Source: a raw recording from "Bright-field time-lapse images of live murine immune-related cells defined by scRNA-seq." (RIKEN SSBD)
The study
The depositors filmed single live mouse cells, then isolated each with an automated cell picker and profiled it by single-cell RNA sequencing, which gave its type. One set covers three cell lines (T cell, leukemia, hematopoietic progenitor), apparently imaged as a mixture (inferred from the file name); another covers primary blood CD4+ T, CD8+ T and B cells.

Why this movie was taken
It is one of many recordings pairing a cell's live appearance with its sequenced type, and was not chosen for any event. This cell was assigned to the hematopoietic progenitor line. No treatment, stimulus or control is recorded; medium, temperature and substrate are unknown. Single panel, label-free greyscale bright field, Nikon Ti2-E, 20x objective, one focal plane; brightness is optical contrast and depends on focus. 30 frames, 1 min apart, 0 to 29 min. The field is a 32 x 32 µm crop, enlarged 4x (0.08 µm per pixel as shown; original 0.32 µm), with fixed contrast and no frames dropped or averaged. The crop appears to be re-centred on the cell, so travel cannot be measured.

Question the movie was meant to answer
What do this cell's shape, edge and internal texture look like over 29 min, and do they change?

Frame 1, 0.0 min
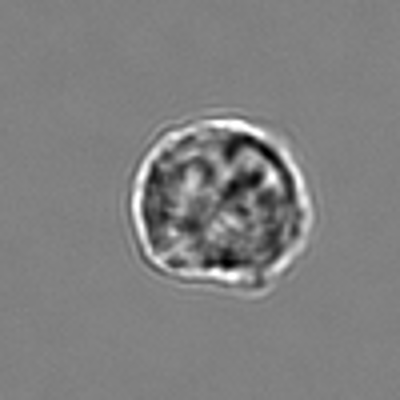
A single mouse hematopoietic progenitor-line cell is resting here, rounded and apparently unattached to any neighbour. Cells like this grow in suspension. In blood-lineage cells generally, a contractile actin-myosin cortex under the plasma membrane holds the body round, while local actin assembly or cortical weakening pushes out ruffles or blebs. Inside, a large nucleus usually leaves limited room for mitochondria, vesicles and granules, which motors and cytoplasmic stirring keep moving. The recording asks how stable this outline and interior are over half an hour, in a cell whose identity was later read from its RNA; no stimulus is recorded.

At the start the cell is about 14 µm across and looks intact, with a continuous, sharply refracting edge and a dense, heterogeneous interior. Its cortex is not perfectly even: one side is flattened, and beside it the margin bulges out at a small notch, perhaps a low bleb or ruffle. The dark arc under the opposite margin and the coarse patches inside could be nuclear folds, chromatin, vacuoles or organelle clusters; without a label, and with contrast depending on focus, I cannot identify the nucleus. Nothing shows a cleavage furrow or widespread blebbing, so the cell is probably viable and not in cytokinesis, though one frame cannot establish either its activity or its cycle stage.

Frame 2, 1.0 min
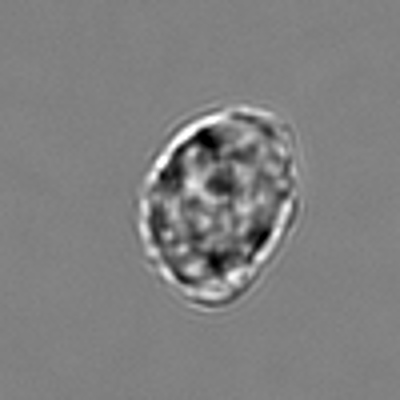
The progenitor has gone from nearly round to oval within a minute, now about 16 by 11 µm with only a slightly smaller outline area. It has therefore probably been reshaped at near-constant volume rather than swelling or shrinking. The likely driver is uneven cortical activity: actomyosin tension squeezes the flanks while cytoplasm moves toward more compliant poles, as in the spontaneous shape changes of other unstimulated blood-lineage cells. A loose, non-spherical cell rolling to show a narrower profile could look the same, and one-minute sampling cannot separate the two.

The cortex also looks different around its perimeter. The earlier notch and bulge are no longer recognisable, while near one end of the oval the margin has become thin and finely scalloped, perhaps with small ruffles or blebs. The dark arc and coarse patches have given way to smaller mottling that I cannot match to the earlier structures, so the arc is not a fixed landmark; internal rearrangement, rotation or a focus shift could each explain this. No furrow is forming.

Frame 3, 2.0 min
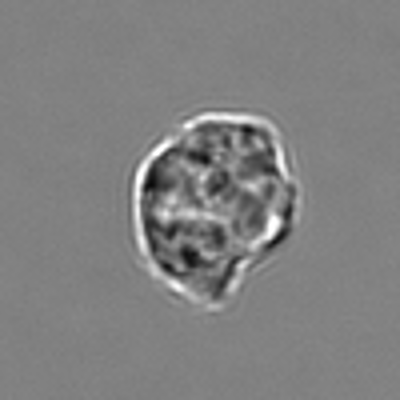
The progenitor is actively deforming its surface: within a minute the smooth oval has become an angular, lobed body about 15 by 13 µm. One end now tapers to a blunt point, and beside it the flank, smooth a minute ago, has become concave and carries a thin shelf outside a bright inner edge. The shelf could be an actin-driven ruffle or a bleb whose old cortex lies beneath it. The taper has little internal texture, as expected where actin or fluid cytosol excludes organelles. A shallow notch also indents the opposite upper margin. Probably the cortex is contracting in some places while protruding in others.

The long axis has kept its direction, and new indentations cannot come from turning a smooth oval in its own plane, so real reshaping is now the better explanation. A dark central body lies in nearly the same place as before, but the rest of the interior does not carry over, so it may be a chance match. The new pale band across the interior could be a nuclear boundary or fold, but focus could also reveal it. The indentations are not a paired equatorial furrow, so there is no sign of cytokinesis.

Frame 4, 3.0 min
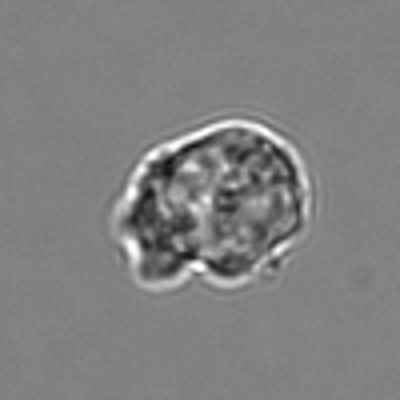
The progenitor is still remodelling its cortex, and probably turned partway as it did so. The pointed end has given way to two blunt lobes separated by a sharp cleft, while the opposite margin has become one smooth convex arc. The longest dimension, still about 16 µm, has swung by about 45°. The smaller lobe, with little internal texture, lies some 40° round from the earlier taper, and the cleft some 30° from the concave flank, all in the same direction. This common shift suggests that the lobe is the taper broadened and the cleft the flank pinched deeper, carried round by turning or cortical flow. Turning alone is not enough, because the outline is not a rotated copy; pressure-driven or actin-driven bulging on either side of a locally contracted cortex would supply the rest.

The broad shelf has gone, leaving only a small speck against that flank. Such quick loss favours a transient ruffle or bleb, though the speck could be a membrane remnant or debris. A blurred bulge at the narrower end may be another protrusion lying out of focus. The interior now shows finer mottling that cannot be matched to the earlier pattern, and the pale band is no longer recognisable, weakening its reading as a fixed nuclear boundary. The cleft is one-sided, so it does not indicate cytokinesis.

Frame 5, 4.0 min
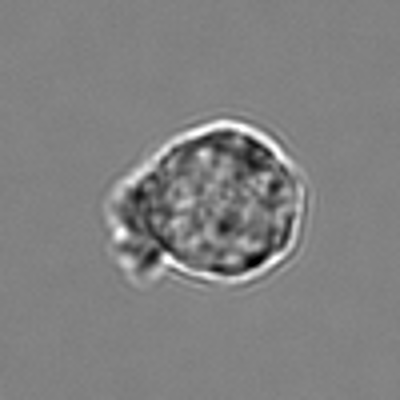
The progenitor has gathered most of its volume into one rounded body about 13 µm across, leaving a small, crumpled knob, roughly 4 µm wide, at the narrower end. The broad lobe has filled out, while the smaller lobe has shrunk. The cleft between them now seems to have shifted toward that end, as the neck beside the knob. Cortical contraction there probably wrinkled the membrane and pushed cytoplasm into the main body. The result resembles the uropod, the contracted rear of polarised blood-lineage cells, but direction of travel cannot be read here. A cluster of blebs, or a lobe tilted out of focus, would also fit.

A dark curved line now separates the main body from this end. It continues the body's outline, so it could be a constricted cortical fold or the nuclear edge. The interior is more evenly granular, and the speck by the flank is gone, consistent with loose debris or a retracted remnant. The pinch is far off-centre, arguing against cytokinesis.

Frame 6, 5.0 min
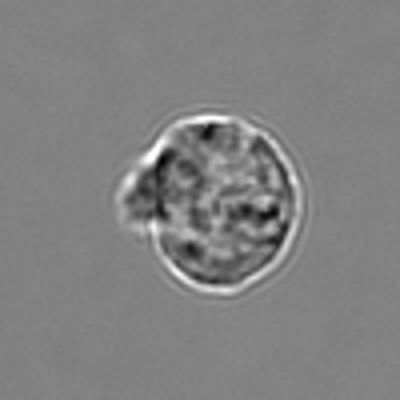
The progenitor is drawing its small end in and rounding up further. The main body is now a smooth oval about 12 by 14 µm, and the crumpled knob has become one compact, blunt wedge projecting about 3 µm. The smooth margin where the wrinkled part sat suggests that its membrane folds or blebs were retracted, probably as cortical contraction returned their cytosol to the body. Rotation could also have hidden them.

The appendage now sits farther round the body, with a sharp notch on only one flank, so either the contracted zone shifted along the cortex or the cell turned. A protrusion at this end in successive frames fits a uropod-like pole somewhat better than unrelated blebs, but its identity is not certain. The dark line at its base still continues the body's contour, again compatible with a cortical fold or nuclear edge. Inside, fine granularity has given way to coarser clumps, through organelle rearrangement or a different focal section.

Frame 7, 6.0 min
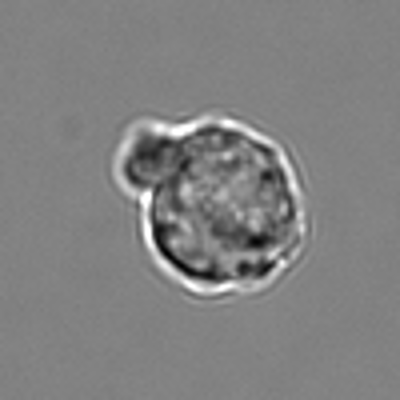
The progenitor has re-expanded its small end instead of continuing to absorb it, so the rounding up I described at 5 min was only a pause. The blunt wedge is now a round, sharply bounded lobe about 5 µm across, projecting 3 to 4 µm and notched on both flanks. Its smooth outline suggests cytosol pushed through a contracted cortical collar, as in a large bleb. The lobe has also shifted some 35° around the body, in the same direction as the protrusion at this end has moved since 2 min, by cortical flow or cell turning. If taper, smaller lobe, knob, wedge and round lobe are one pole, it has travelled about 120° around the body in four minutes. Its persistence still allows a uropod-like pole, but a textured lobe contains more than clear cytosol.

The line across its base is now fainter and broken, so the lobe probably shares cytoplasm with the body. On the opposite side, a low bulge with a second edge inside it has appeared beside a shallow notch, resembling the shelf at 2 min: probably a new bleb or ruffle. The central interior looks finer and paler, perhaps nucleus, though focus could explain this.

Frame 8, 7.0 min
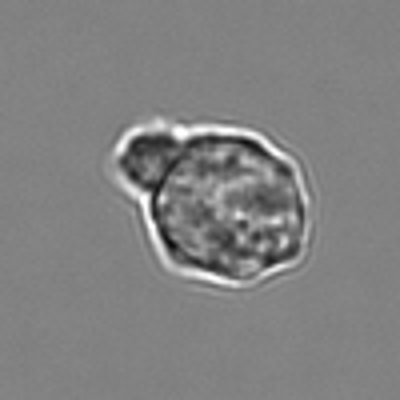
The progenitor has kept its lobe while retracting the protrusion opposite, so the two behave differently. The lobe is still about 5 µm across and in nearly the same position, whereas the low bulge with its second inner edge has gone, leaving a single, angular margin. Loss within a minute suits a bleb re-covered by contractile cortex, or a collapsing ruffle; the lobe's persistence better fits a sustained contracted collar, as at a uropod-like pole. The body is about 1.5 µm shorter along one axis and its margin has flattened into facets, probably from uneven cortical tension, though turning could contribute.

The line across the lobe's base is again dark and continuous, and one flanking notch is sharper, consistent with a tightened neck. Because this line fades and returns, its broken appearance at 6 min was weak evidence for shared cytoplasm; a cortical fold, nuclear edge or overlapping lobe remains possible. The pale central area has become mottled, so it was not a stable nuclear landmark.

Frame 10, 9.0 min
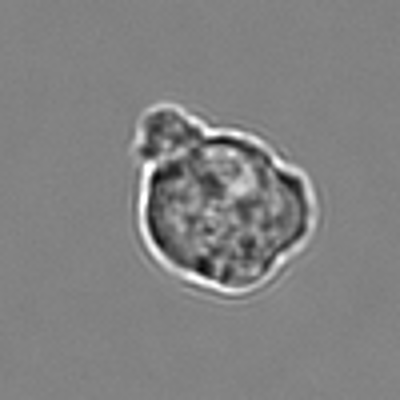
The progenitor is pushing out its margin again on the side roughly opposite the persistent lobe. A thin-edged shoulder with little internal texture formed there by 8 min, and by 9 min a broad bulge about 7 µm wide, notched on both flanks, stands on that side. This fits pressure-driven blebbing or actin-driven spreading where the cortex is compliant, while the rest of the cortex contracts. Protrusion recurring across from a pinched lobe, after retracting at 7 min, modestly supports a front-rear, uropod-like polarity, though without measurable travel this remains a guess.

Lobe and bulge both shifted the same way around the body in the last minute, but by about 18° and 30 to 40°. A rigid turn would carry both equally, and the inner texture cannot be matched at either angle, so the cell may have turned but local reshaping must have contributed. The lobe remains about 5 µm across but is now granular, perhaps with organelles or wrinkled membrane. The dark line at its base broke up again, so it is a poor candidate for a fixed nuclear edge; a changing fold or focus fits better.

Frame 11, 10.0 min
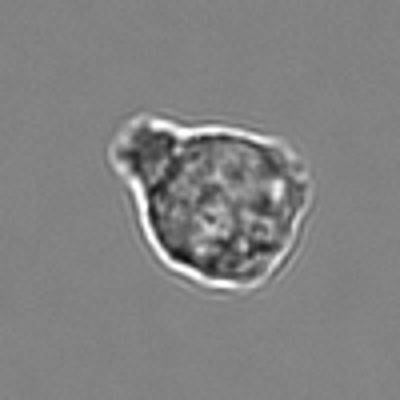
The progenitor is collapsing its broad bulge while keeping the lobe opposite, repeating the asymmetry seen at 7 min. The bulge's thick, smooth edge has become a faint, uneven fringe about 2 µm deep outside a dark inner contour that continues the body's outline. That would fit a bleb wrinkling as new cortex contracts beneath it, or a ruffle folding back; part of it tilting out of focus could look similar.

The lobe has lost the sharp notch on one flank, so the body now tapers into it. The contracted collar has probably relaxed on that side, making the cell more teardrop-shaped and the lobe more uropod-like than bleb-like. Its tip is blurred and may be ruffled or lifted out of focus. Lobe and fringe have both shifted back around the body by about 12 to 18°, reversing much of the last minute's movement. Their similar angles suit a small rocking of the whole cell better than separate cortical flows, although the inner texture, which has changed again, gives no independent sign of it. The nucleus remains unidentified.

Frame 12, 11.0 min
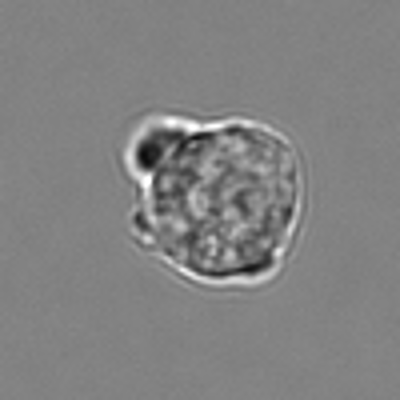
The progenitor has finished retracting the bulge opposite the lobe and is now deforming its cortex elsewhere. The fringe is gone, leaving a smooth convex arc, and the main body has rounded to about 12 to 13 µm. That fits a renewed contractile cortex returning cytosol to the body. The lobe has shortened, projecting only 2 to 3 µm, and its lower notch is sharp again, so the collar relaxation I inferred at 10 min was brief or a viewing effect. The lobe's dark core could be packed organelles, but a compact lobe slightly out of focus would refract similarly.

A small knob, about 2 µm across, has appeared on the previously smooth flank near the lobe, probably a bleb or ruffle. A low shoulder beside a new notch has also formed on the far lower margin. Protrusion is therefore not confined opposite the lobe, which weakens the simple front-rear reading. The lobe's bearing barely changed, so turning has paused in this view.

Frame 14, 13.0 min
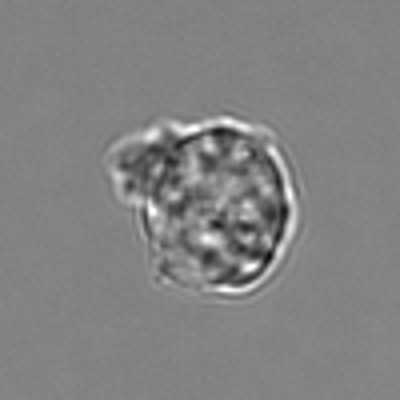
The progenitor keeps its pinched lobe while small protrusions come and go elsewhere. By 12 min the flank knob and the lower notch had smoothed away, and a thin crescent with a second edge inside it stood roughly opposite the lobe. By 13 min that side is mostly a single thick edge again, while a thin, faint-edged corner with little texture has formed at the lower flank. Such one-minute turnover fits blebs or ruffles being retracted by renewed cortex, and the scattered sites still argue against one stable front.

The lobe blurred at 12 min, then became a crumpled, granular lobe about 6 µm wide, projecting 3 µm or slightly more. Cytoplasm and organelles may have re-entered it as its membrane wrinkled, or it may have tilted into focus. Its dark core has gone, so it was more likely refraction or a transient cluster than a lasting organelle pack. The interior is coarser, but no nucleus is identifiable.

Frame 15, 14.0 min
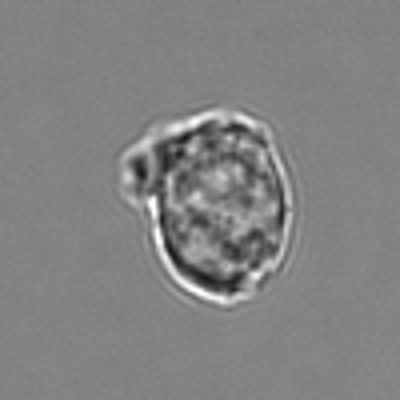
The progenitor is lengthening its body while drawing in its lobe, so cortical tension is probably squeezing the flanks and shifting cytoplasm along the long axis. The body is now an oval about 15 to 16 by 11 µm, against roughly 14 by 12 µm a minute ago, though turning could contribute. The thin corner on the lower flank has given way to a thick, smooth, convex edge, as expected if renewed cortex retracted a bleb or ruffle. A small ragged notch has opened on the lower margin farther from the lobe, the latest in a series of scattered local deformations.

The lobe has narrowed from about 6 to 4.5 µm and lost its granularity, and its dark core is back. A core that returns with compaction is better explained by refraction or crowded contents than by one chance cluster. One flank now runs straight into the body while the other stays sharply notched, so the collar looks one-sided again. Dark arcs partly enclose a paler central area, possibly the nucleus, but earlier pale areas did not last.

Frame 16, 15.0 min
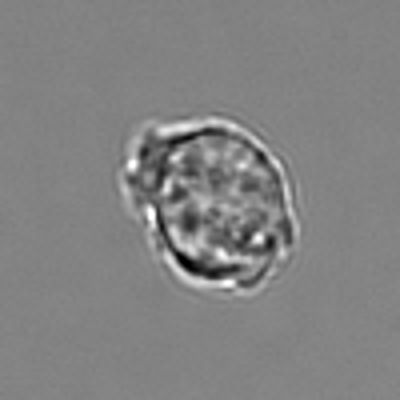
The progenitor has shortened its elongated body while pushing out new margin where the lower edge was ragged a minute ago. The body has gone from about 15 to 16 by 11 µm to roughly 14 by 12 µm, so the flank squeeze I inferred at 14 min was short-lived. It lost more length than it regained in width, and its outline area fell by some 8%; the cell therefore probably also tilted or deepened out of the plane. The notch has become a low bulge about 5 µm wide, with a thin edge, little internal texture and a dark contour inside that continues the body's curve. That fits cytosol lifting membrane off a weakened or torn cortex, as in a bleb, though a ruffle remains possible. It lies some 30° from directly opposite the lobe, near but not on the front-rear axis.

The lobe has broadened to about 6 to 7 µm, flattened and become granular, its single dark core replaced by small spots, much as at 13 min. This repeat suggests its collar alternately tightens and loosens, although tilting through focus would also produce it. The paler central area is mottled again, so it was not a stable nuclear landmark.

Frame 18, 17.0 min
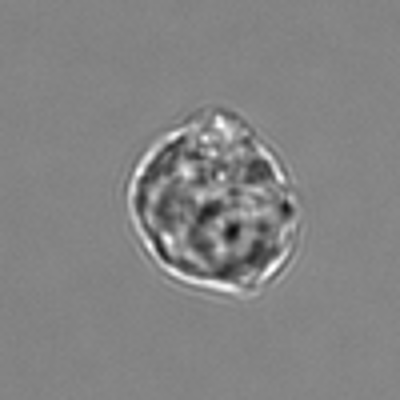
The progenitor has relaxed the neck of its lobe and merged it broadly with the body. By 16 min the lobe had spread into a wide, ragged, granular region with no line across its base. By 17 min it is a blunt cone tapering smoothly from a body about 13.5 by 15 µm. Fine granules now run from the cone into the interior without a break, so the two probably share cytoplasm, as would follow if the contracted collar let go. That makes the base line more likely a cortical fold than a nuclear edge, though tilting of the lobe toward the viewer could also hide it.

By 16 min the lobe and the opposite thin-edged bulge had shifted the same way by some 30 to 40°, so the cell may have turned. By 17 min the lobe's bearing had moved roughly another 30° in that direction, while the bulge disappeared, consistent with bleb or ruffle retraction. The interior shows no matching rotation in either minute, so flow of the cortex around the body is as likely as turning of the whole cell. The flank beside the cone is newly notched, so the cortex remains uneven. The coarser interior still reveals no definite nucleus.

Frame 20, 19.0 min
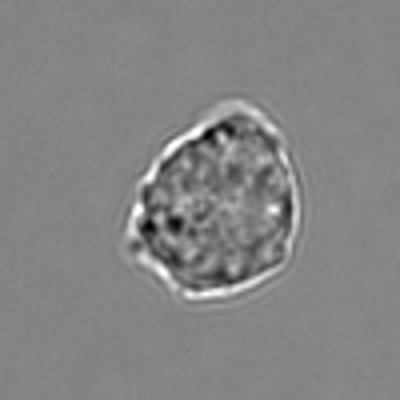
The progenitor has reversed the relaxation of its neck and then apparently taken its lobe back into the body. By 18 min the broad cone had narrowed to a finger-like lobe about 4 µm wide, projecting roughly 3 µm, from a 13 µm body, and had leaned about another 25° around the body in the same direction as before. One flank was concave and the other nearly straight, so cortical contraction was probably one-sided. No line crossed its base and its texture ran into the body, which again suggests shared cytoplasm.

By 19 min only a blunt, nearly texture-free cap remains, about 15° back from that bearing, and the cell is about 14 by 16 µm. Contraction could have driven the lobe's contents inward, leaving clear cytosol or actin under the cap. The interior partly kept its pattern through this minute without rotating, so absorption is a better explanation than a roll of the whole cell, although the lobe alone may have tilted. If it was absorbed, the uropod-like pole I followed is not permanent.

A small knob, about 2 µm across, now projects from the lower flank, probably a new bleb or ruffle. Two compact dark spots nearby could be vesicles or granules; a similar dark spot lay in that region a minute earlier.

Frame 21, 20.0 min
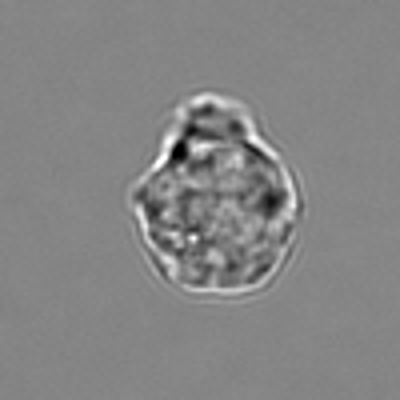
The progenitor has a pinched lobe again at nearly the bearing of the 19 min cap. The lobe is about 6 µm wide, projects roughly 3.5 µm and is concave on both flanks, while the body is now about 13 by 12 µm. Overall length is still about 16 µm, so a contracted cortical collar probably re-cut the tapered end into body and lobe, more than pushing out a new protrusion. My suggestion that the pole had been lost was therefore premature: its cortex may have stayed specialised while its neck relaxed, or the lobe had simply tilted out of view.

A dark line with a bright inner border again crosses the base, returning with the neck as a cortical fold would. The lower-flank knob is gone, and a small pointed corner stands higher on that flank. If it is the same protrusion, it shifted the opposite way to the lobe, which favours local reshaping over simple in-plane turning. The two dark spots nearby have gone, so they were not lasting landmarks.

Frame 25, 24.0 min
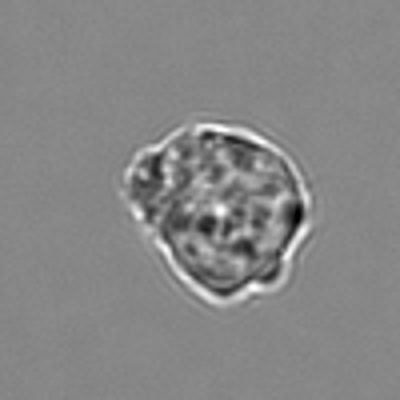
The progenitor has lost its pinched neck and formed it again, while the pole itself stayed recognisable. By 21 min the lobe was granular and lay against one flank; by 22 min it had merged into an angular body, leaving a ragged margin. That roughness was still there at 23 min, spread along one side, and by 24 min the same side carries a granular lobe about 6 µm wide, projecting 2 to 3 µm. A patch of wrinkled cortex probably persists while contraction at its base tightens and relaxes, which supports my 20 min correction. Its bearing moved some 60° around the body, about two-thirds of it by 22 min, through turning or cortical flow. This carries it back the way it came, close to where the lobe stood at 14 to 15 min.

Elsewhere the smooth cortex keeps deforming: a low bulge present at 23 min has gone, and a new knob about 3 µm wide, probably a bleb, stands roughly but not exactly opposite the lobe. An inner contour crosses its base, as if membrane lifted from older cortex. A central refractile spot with a dark patch beside it held its place from 23 to 24 min, perhaps a granule, though focus could create it.

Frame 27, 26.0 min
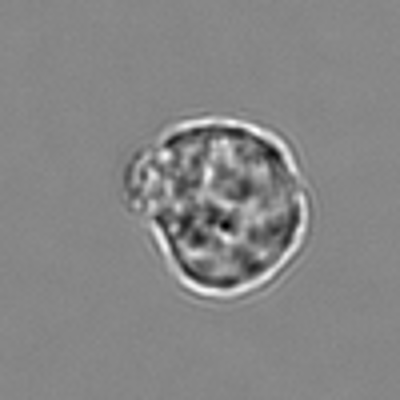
The progenitor has smoothed most of its cortex while keeping the wrinkled lobe. By 25 min the 3 µm knob had been retracted and the angular lower margin rounded off, and by 26 min the body is about 12 by 14 µm. The lobe's bearing hardly changed, so turning in view is a poor explanation for the knob's loss; renewed cortex contracting beneath a bleb fits better. From 25 to 26 min the interior also kept much of its pattern without rotating, so the cell held its orientation in that minute. A low, thin-edged bulge with a contour inside it stood roughly opposite the lobe at 25 min, then shrank to a small break in the margin, probably another short-lived bleb or ruffle.

The lobe remains about 5 µm wide, projecting 2 to 3 µm, but has lost its bright rim and looks coarsely granular. Its membrane may have crumpled, or it may have tilted out of focus. No line crosses its base, compatible with shared cytoplasm. The central bright spot has faded, while the dark patch beside it, already there at 24 and 25 min, has stayed as a compact dark spot. They are therefore two neighbouring structures, perhaps vesicles or granules, and the best interior landmark so far, though a short-lived one.

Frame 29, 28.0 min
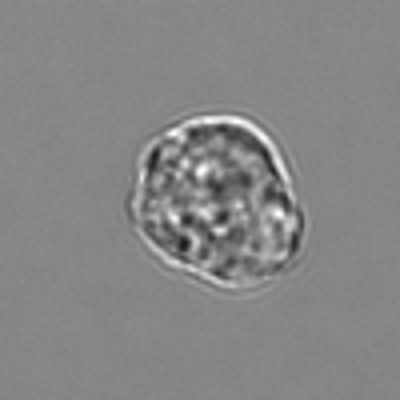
The progenitor has taken its wrinkled lobe back into the body and, within two minutes, pushed out margin on nearly the opposite side. By 27 min the lobe's place was a flattened flank with a curved contour just inside it, and the cell was about 12 by 15 µm, as if the neck had relaxed and its contents had spread into the body. A small pale corner below that flank, probably a bleb or ruffle, had gone by 28 min.

Now a low bulge about 6 to 7 µm wide swells opposite, with a faint edge and coarse texture, while the lower margin is slightly concave. Cortical contraction there may have pushed cytoplasm into a more compliant region. The texture resembles the wrinkled lobe, so the pole could instead have rolled over or under the body. My view of one persistent, specialised pole is therefore less secure: either it was absorbed, or the cell turned out of plane. No paired furrow has formed, so cytokinesis remains unsupported.

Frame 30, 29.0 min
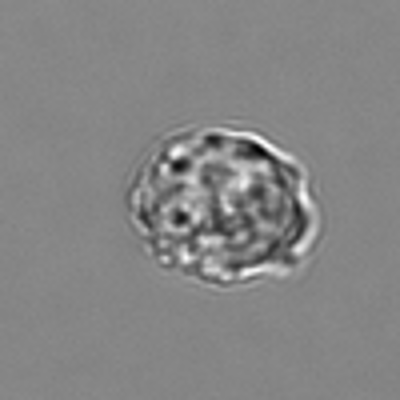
The progenitor ends the recording still reshaping its cortex. Its outline has changed little in proportion, from about 15 by 13 µm to 15 by 12.5 µm, but its long axis has swung by some 40°, either by squeezing along a new direction or by turning. The coarse bulge is now a thin shelf, 1 to 2 µm deep, with a bright edge outside a dark contour that continues the body's curve, and it ends at a sharp lower notch. That resembles membrane lifted from older cortex, or a ruffle, and it weakens my 28 min idea that the wrinkled pole had rolled to this side.

The lower flank away from the shelf, smooth a minute ago, is now ragged and beaded. The wrinkled cortex may be returning there, or small blebs may have formed. Two dark spots with pale surrounds could be vesicles or granules, but focus prevents secure tracking.

Over 29 min, the cell kept a bounded body while its edge and visible texture changed almost every minute. Cytokinesis was not seen, a lasting front was not established, and the nucleus stayed unidentified.

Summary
This hematopoietic progenitor-line cell behaves like a pressurised body inside an uneven, restless cortex. In blood-lineage cells generally, actomyosin tension holds the body round, while weak or actin-rich sites let blebs or ruffles out. That mechanism is inferred here, because nothing was labelled.

The cell began nearly round, about 14 µm across (0 min), and became oval, angular and cleft by 1 to 3 min. From 4 min it carried a small pinched lobe, which was wedge-like at 5 min and compact with a dark core at 11 min. If the 2 min taper was the same pole, it swept about 120° around the body by 6 min. It stayed near that bearing until 15 min, swung a further 80 to 90° by 18 min, and returned by 24 min. Its neck apparently tightened and relaxed: the lobe merged with the body by 17 min, flattened to a cap at 19 min, was pinched again at 20 and 24 min, and was gone by 27 min. Elsewhere, thin-edged bulges and knobs usually vanished within one to two minutes. Bleb retraction by re-formed cortex takes about that long in other cells [PMC4632591]. The cell ended as an oval with a shelf on one side and a beaded flank (29 min). Turning may have contributed, but the interior gave no independent evidence of it. No cytokinesis was seen.

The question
The movie answers partly. Shape and edge clearly change: the cell is nearly round at 0 min, bears a wedge at 5 min, a lobe plus a knob at 11 min, tapers at 19 min, and is oval with a shelf and ragged flank at 29 min. The body nevertheless stays bounded and roughly 11 to 16 µm across, its outline area staying within about 14% of 140 µm². The edge is mostly continuous and refractile, interrupted by notches, thin-edged bulges and wrinkled patches. The interior stays densely mottled, but frames one minute apart mostly resemble each other little more than distant ones. It clearly held its pattern in place only from 18 to 19 and 25 to 26 min. A bright spot and dark patch near the centre lasted about three minutes from 23 min; no nucleus was identified. In a rounder T-line cell from the same dataset, dark bodies could be followed for most of the recording, so one-minute sampling alone need not erase the interior. Here movement, turning and focus still cannot be separated. Three other progenitor-line recordings also reshape their edges. One carries a similar pinched, dark-cored lobe that moves around the body; one has none that lasts. The lobe therefore recurs but is not constant in these few cells.

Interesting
1. The lobe outlasted the other protrusions, recurring from 4 to 26 min while its neck opened and closed. It could be a uropod-like pole: polarised human CD34+ progenitors carry moesin, CD43 and CD44 on a uropod while they migrate [PMC2794375]. Confidence is low to moderate, since its bearing swung widely and no travel or stimulus is recorded. Live imaging of myosin II and ezrin or CD44 in 3D, with and without a ROCK inhibitor, would test this.

2. Thin-edged bulges often showed a dark contour beneath that continued the body's curve (15 and 29 min), suggesting membrane lifted off older cortex as a bleb. Confidence is moderate; a ruffle remains possible. Fast imaging of membrane and F-actin should show initially actin-poor bulges if they are blebs. Arp2/3 inhibition should suppress ruffles but could itself increase blebs, as Arp3 loss does in T cells [PMC7028084].

3. The lobe alternated between compact with a dark core (11, 14 min) and broad and granular (13, 15 min), perhaps through cyclic neck contraction moving cytoplasm in and out. Confidence is low, because tilting through focus would look similar. Volumetric imaging of a cytosolic dye, with photobleaching of the lobe, would show whether its contents exchange with the body.

